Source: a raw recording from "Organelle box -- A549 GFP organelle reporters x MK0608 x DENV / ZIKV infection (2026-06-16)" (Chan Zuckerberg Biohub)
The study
Live human lung adenocarcinoma cells (A549), each well carrying one GFP organelle marker and one mCherry virus reporter, are filmed with or without dengue or Zika virus, and with the viral replication inhibitor MK-0608 or its solvent DMSO.

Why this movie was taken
It is one of 16 fields of the dengue-infected, DMSO (vehicle) condition, in a collection that compares organelles and virus reporters across infection and drug arms; it was not chosen for what it shows. Top left: GFP-SEC61B, an endoplasmic reticulum marker (maximum projection, perhaps not the whole cell depth). Top right: label-free phase, one plane. Bottom left: mCherry pAL40, a dengue infection sensor; from general knowledge, such sensors are anchored in the endoplasmic reticulum, can be cut by the viral protease, and are read by their location in the cell. Bottom right: merge, GFP green, mCherry magenta. Spinning-disk confocal, 0.353 µm per pixel. Only 4 frames, at 0, 6, 12 and 18 h after the first; filming began a few hours after virus addition, dose not given. Cells can move, divide or detach unseen between frames. Gamma 0.7, contrast fixed, brightest parts can saturate; no bleaching, drift or focus correction.

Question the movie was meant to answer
Do the distribution of the endoplasmic reticulum marker, the location of the sensor, and the cells' shape or number change over 18 h in this infected, vehicle-treated well, and if so in which cells and when?

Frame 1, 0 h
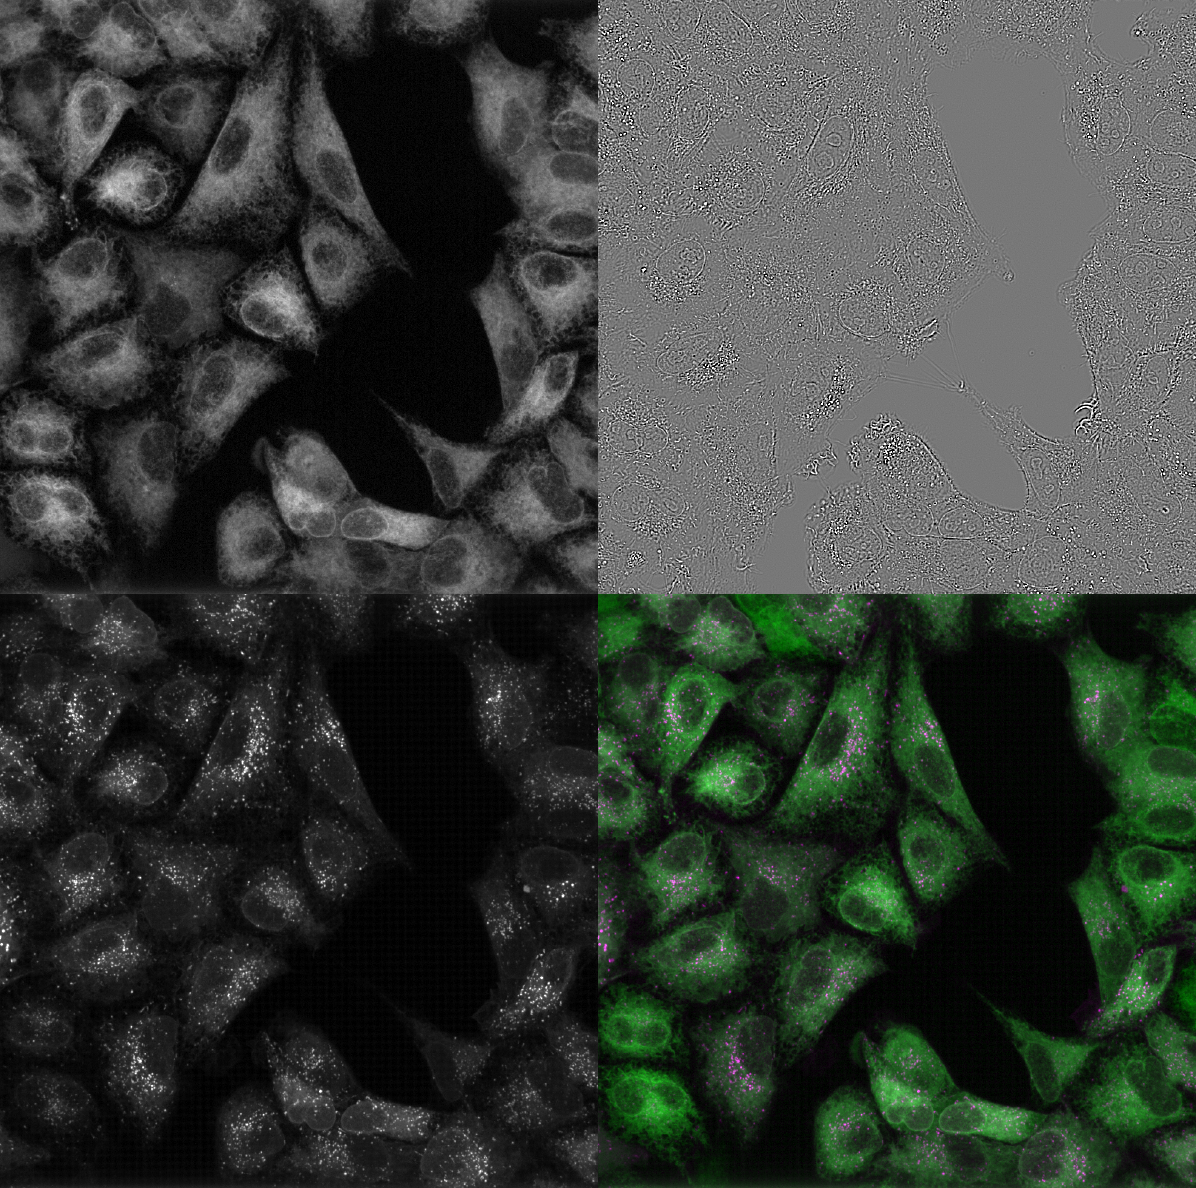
These A549 lung epithelial cells fold and insert membrane and secreted proteins in the endoplasmic reticulum (ER), a continuous network that includes the nuclear envelope. SEC61B, a subunit of the ER's protein-conducting channel, reports where that membrane lies. From other work, dengue virus translates its RNA at the ER as one polyprotein, cuts it with host and viral NS2B-NS3 proteases, and remodels the membrane into replication compartments. The sensor sits in the same membrane; if viral protease cuts it, the freed mCherry should relocate, in many such designs to the nucleus. With only the solvent present, replication should be unhindered in any infected cell.

A few hours after virus addition, the cells still look healthy: they are spread and attached around a cell-free gap, and their ER is dense around the nucleus, thins into a reticular periphery and traces nuclear rims. SEC61B level varies between cells, probably through unequal expression. The sensor marks faint ER and nuclear rims, plus many bright juxtanuclear puncta that SEC61B does not match. These are probably endosomes or lysosomes holding acid-resistant mCherry from normal turnover, though sensor aggregates are possible. No nucleus is clearly filled with sensor, so protease activity is not yet evident; this cannot tell uninfected cells from early infected ones.

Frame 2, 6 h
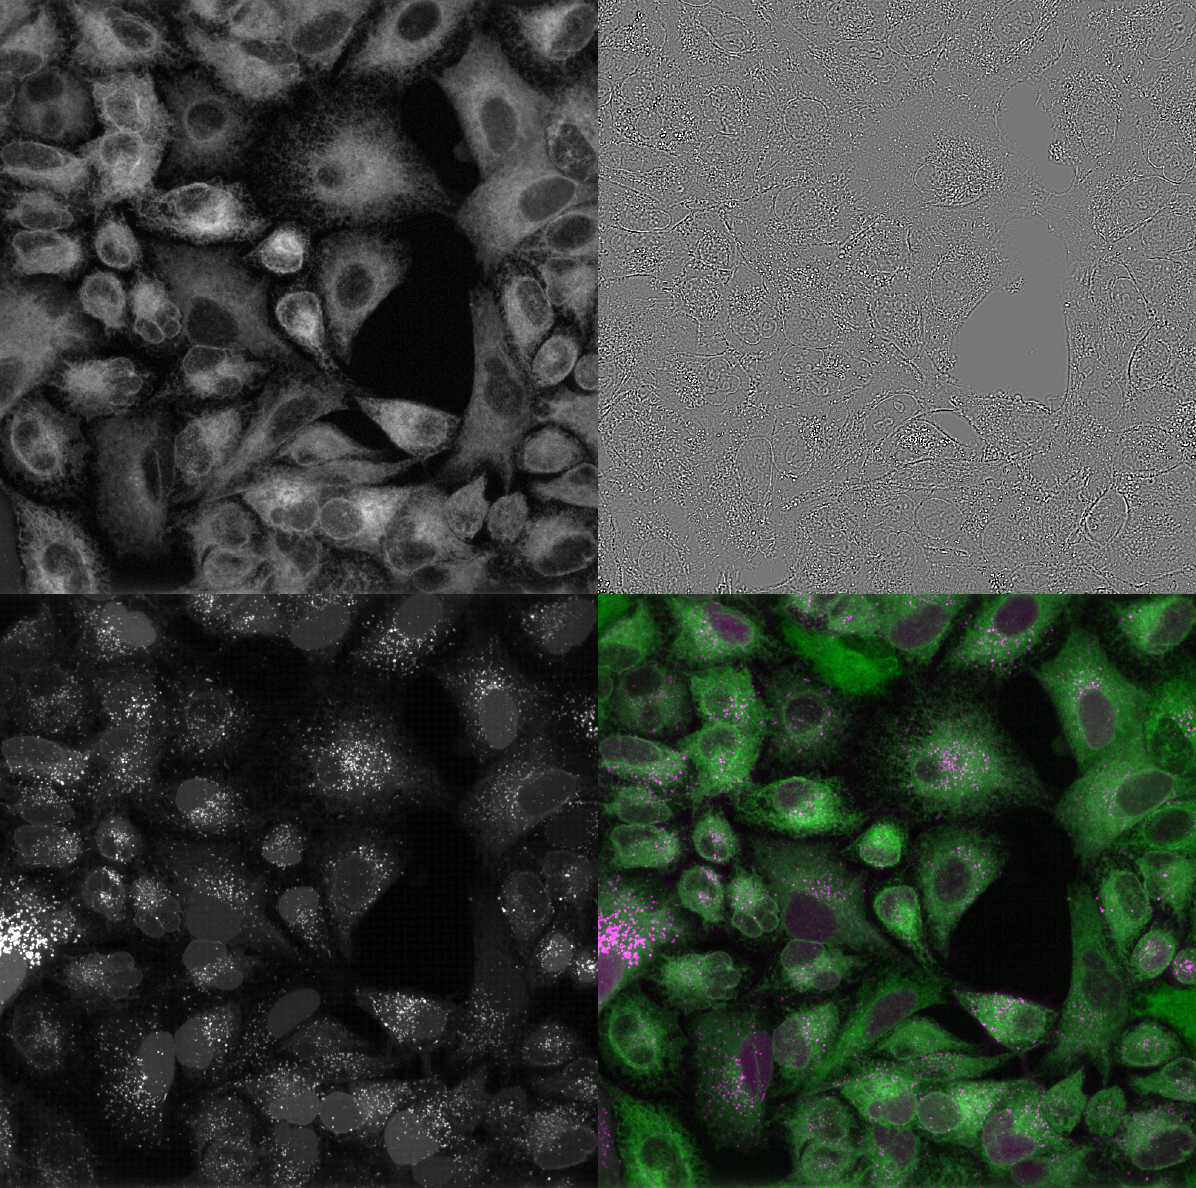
Viral protease has probably become active in many of these cells. Diffuse sensor now fills well over a dozen nuclei that SEC61B only outlines, so mCherry has left the ER membrane and accumulated inside them. One broad, dim-SEC61B cell left of the gap appears to have stayed in place, and its nucleus went from slightly dimmer than its cytoplasm to clearly brighter. This fits dengue polyprotein reaching enough NS2B-NS3 to cut the sensor. Background cleavage is unlikely, since uninfected fields of the same study show no filled nuclei at this time and a drug-treated infected field shows almost none. In another cell line, a comparable ER-anchored reporter began entering nuclei about 8 h after dengue infection and did not do so in uninfected cells [PMC9640912]. Neighbours with dark nuclei may be uninfected, at an earlier stage or low in sensor. The puncta persist in both groups, and in uninfected wells, so they do not report cleavage.

Responding cells remain spread, with a continuous ER and no consistent SEC61B rearrangement, so the sensor shifts before any gross ER or shape change. The population is denser and the gap smaller, probably through division and migration. A few cells have lobed nuclei, perhaps from faulty division, but these are not clearly linked to the sensor response.

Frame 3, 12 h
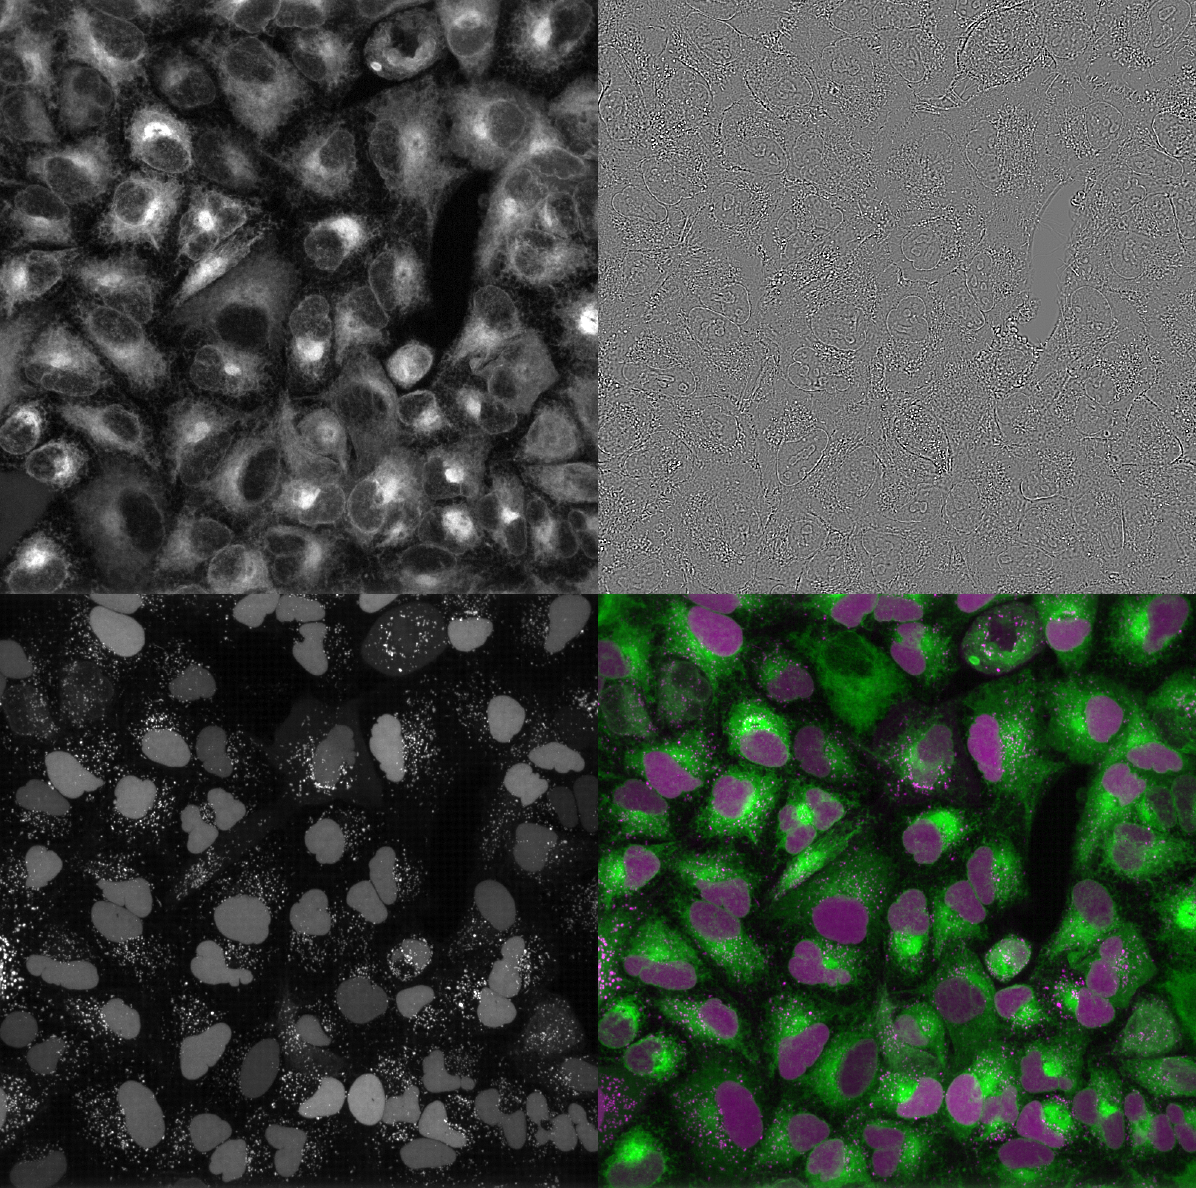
The infection has probably advanced in most of this population, and the ER is now being reorganized. Most nuclei hold cleaved sensor, roughly twice as brightly as the filled ones at 6 h, while diffuse sensor in the cytoplasm has fallen to about half and its ER and nuclear-rim pattern is lost in most cells. The ER-anchored pool is therefore being emptied into nuclei by mounting NS2B-NS3 activity. So many cells responding within 12 h fits infections from the initial virus maturing at different rates better than a later round of cell-to-cell spread, although new infections are not excluded. In many of these cells, SEC61B has concentrated in a compact mass beside the nucleus over a dimmer peripheral network, and several nuclei are indented around it. In other work, dengue and Zika viruses gather host ER into perinuclear replication compartments, shown for Zika to hold viral proteins and double-stranded RNA [PMC10754076], so this is probably viral remodelling, though ER stress or local thickening could contribute. Uninfected fields of the same age show neither change, and an infected field given MK-0608 has only a few filled nuclei and no such gathering, so both probably depend on viral replication.

The steps are not tightly coupled: the broad cell left of the gap has a brighter sensor-filled nucleus but still diffuse SEC61B. A strongly SEC61B-positive cell near the top lacks sensor in cytoplasm and nucleus alike, as it did at 6 h, so it probably expresses little.

Most cells remain attached, and the gap has narrowed. A large rounded cell near the top has sensor throughout its body around an ER-free centre, probably mitosis with the nuclear envelope open.

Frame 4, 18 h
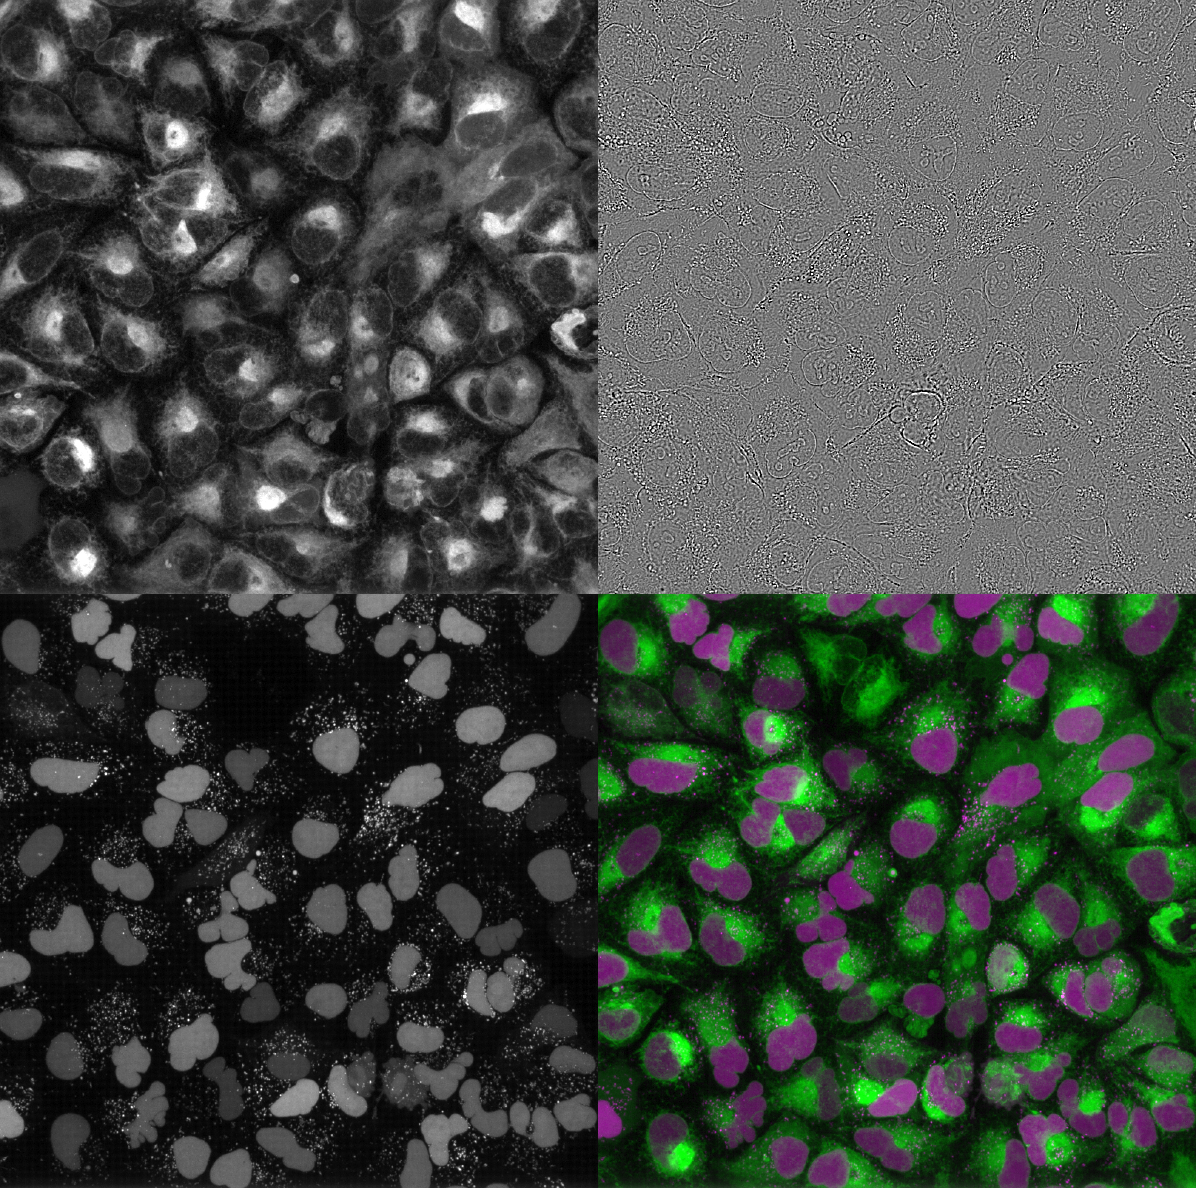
The infection is probably in an advanced stage, with ER remodelling now catching up with sensor cleavage. Nuclear sensor is only about a fifth brighter than at 12 h, so its rise has slowed, probably because little ER-anchored sensor is left to cut. A larger share of cells now carries a compact SEC61B mass beside the nucleus, and the masses together cover about a third more area, often beside a kidney-shaped or lobed nucleus. This fits continued membrane accumulation at viral replication sites, with ER stress still possible. An infected field given MK-0608 has many filled, though dimmer, nuclei by now but few such masses, so the drug delays rather than abolishes cleavage, and cleavage again precedes ER gathering. Two adjoining sensor-poor cells now stand near the top, perhaps the one seen earlier and a daughter or neighbour. One has gained such a mass, supporting low sensor expression rather than absence of infection. Two dim-sensor cells at upper left keep diffuse ER, as does a strongly sensor-filled cell spread across the former gap, so coupling remains loose.

The layer has closed the gap without widespread detachment. One blebbed cell near the centre may be dying. Where the large rounded cell stood, lobed nuclear masses joined by a bridge and a small separate sensor-filled body suggest faulty mitotic exit, but the division itself went unseen.

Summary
Dengue virus makes its polyprotein at the endoplasmic reticulum (ER), where host and viral proteases cut it and membranes are reshaped for replication. The sensor sits in this membrane and probably sends mCherry to the nucleus when NS2B-NS3 cuts it; SEC61B reports the ER itself. At 0 h the A549 cells had a reticular ER, and the sensor marked faint ER, nuclear rims and juxtanuclear puncta, with no clearly filled nucleus. By 6 h well over a dozen nuclei held diffuse sensor while the ER looked largely unchanged. By 12 h most nuclei were filled, about twice as brightly, the ER-bound sensor pool was largely lost, and many cells had gathered SEC61B into a compact mass beside an often indented nucleus. By 18 h a larger share of cells had this mass, while nuclear sensor had risen only about a fifth further. Protease activity thus probably built up first, in most cells within 12 h, and ER remodelling followed. The cells kept crowding, closed the gap and mostly stayed attached, so infection had not yet caused widespread death.

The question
Largely answered. The sensor's location clearly changes: it enters many nuclei by 6 h and most by 12 h, leaving the ER. SEC61B distribution also changes, in many cells at 12 h and more at 18 h, mostly but not only in cells with sensor-filled nuclei. This field alone cannot assign these changes to dengue, but the companion fields can in large part: three uninfected fields (two with DMSO, one with MK-0608) show neither filled nuclei nor an increase in ER masses through 18 h, and a second infected DMSO field repeats both. An infected field with MK-0608 fills nuclei about 6 h later and forms few masses, so both responses probably depend on viral replication. Crowding and gap closure also occur without virus and so are not infection effects; few cells round or bleb. No viral protein is stained, each well is a single replicate, and six-hour gaps leave onset times coarse and prevent most cells from being followed individually.

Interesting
1. Sensor cleavage and ER remodelling are loosely coupled. The broad cell left of the gap had a filled nucleus at 6 and 12 h but diffuse ER, whereas a sensor-poor cell near the top gained an ER mass. The MK-0608 field also has many filled nuclei at 18 h with few masses. Sensor level, infection stage or virus load could explain this. Confidence is moderate; hourly imaging, then NS3 and double-stranded RNA staining of the same cells, would test it.

2. The brightest sensor puncta become fewer at 12–18 h: their share falls by about half from 0 to 18 h, here and in the second infected DMSO field. Cleavage may divert mCherry from lysosomal turnover. Confidence is low, since smaller declines occur in some uninfected or drug-treated fields, and wider scatter of the puncta is not established; LAMP1 labelling and a cleavage-resistant sensor would help.

3. Lobed nuclei are conspicuous late, including a flower-like one at 18 h, but a true increase is not established. Sensor filling makes their outlines easier to see, and lobed nuclei occur at 0 h, in uninfected fields and in MK-0608 cells without ER masses. ER masses may still press on some nuclei, while faulty mitosis may produce others. Confidence is high for the shapes but low for the cause. Frequent imaging with histone and tubulin markers, with and without virus and MK-0608, could separate these routes.

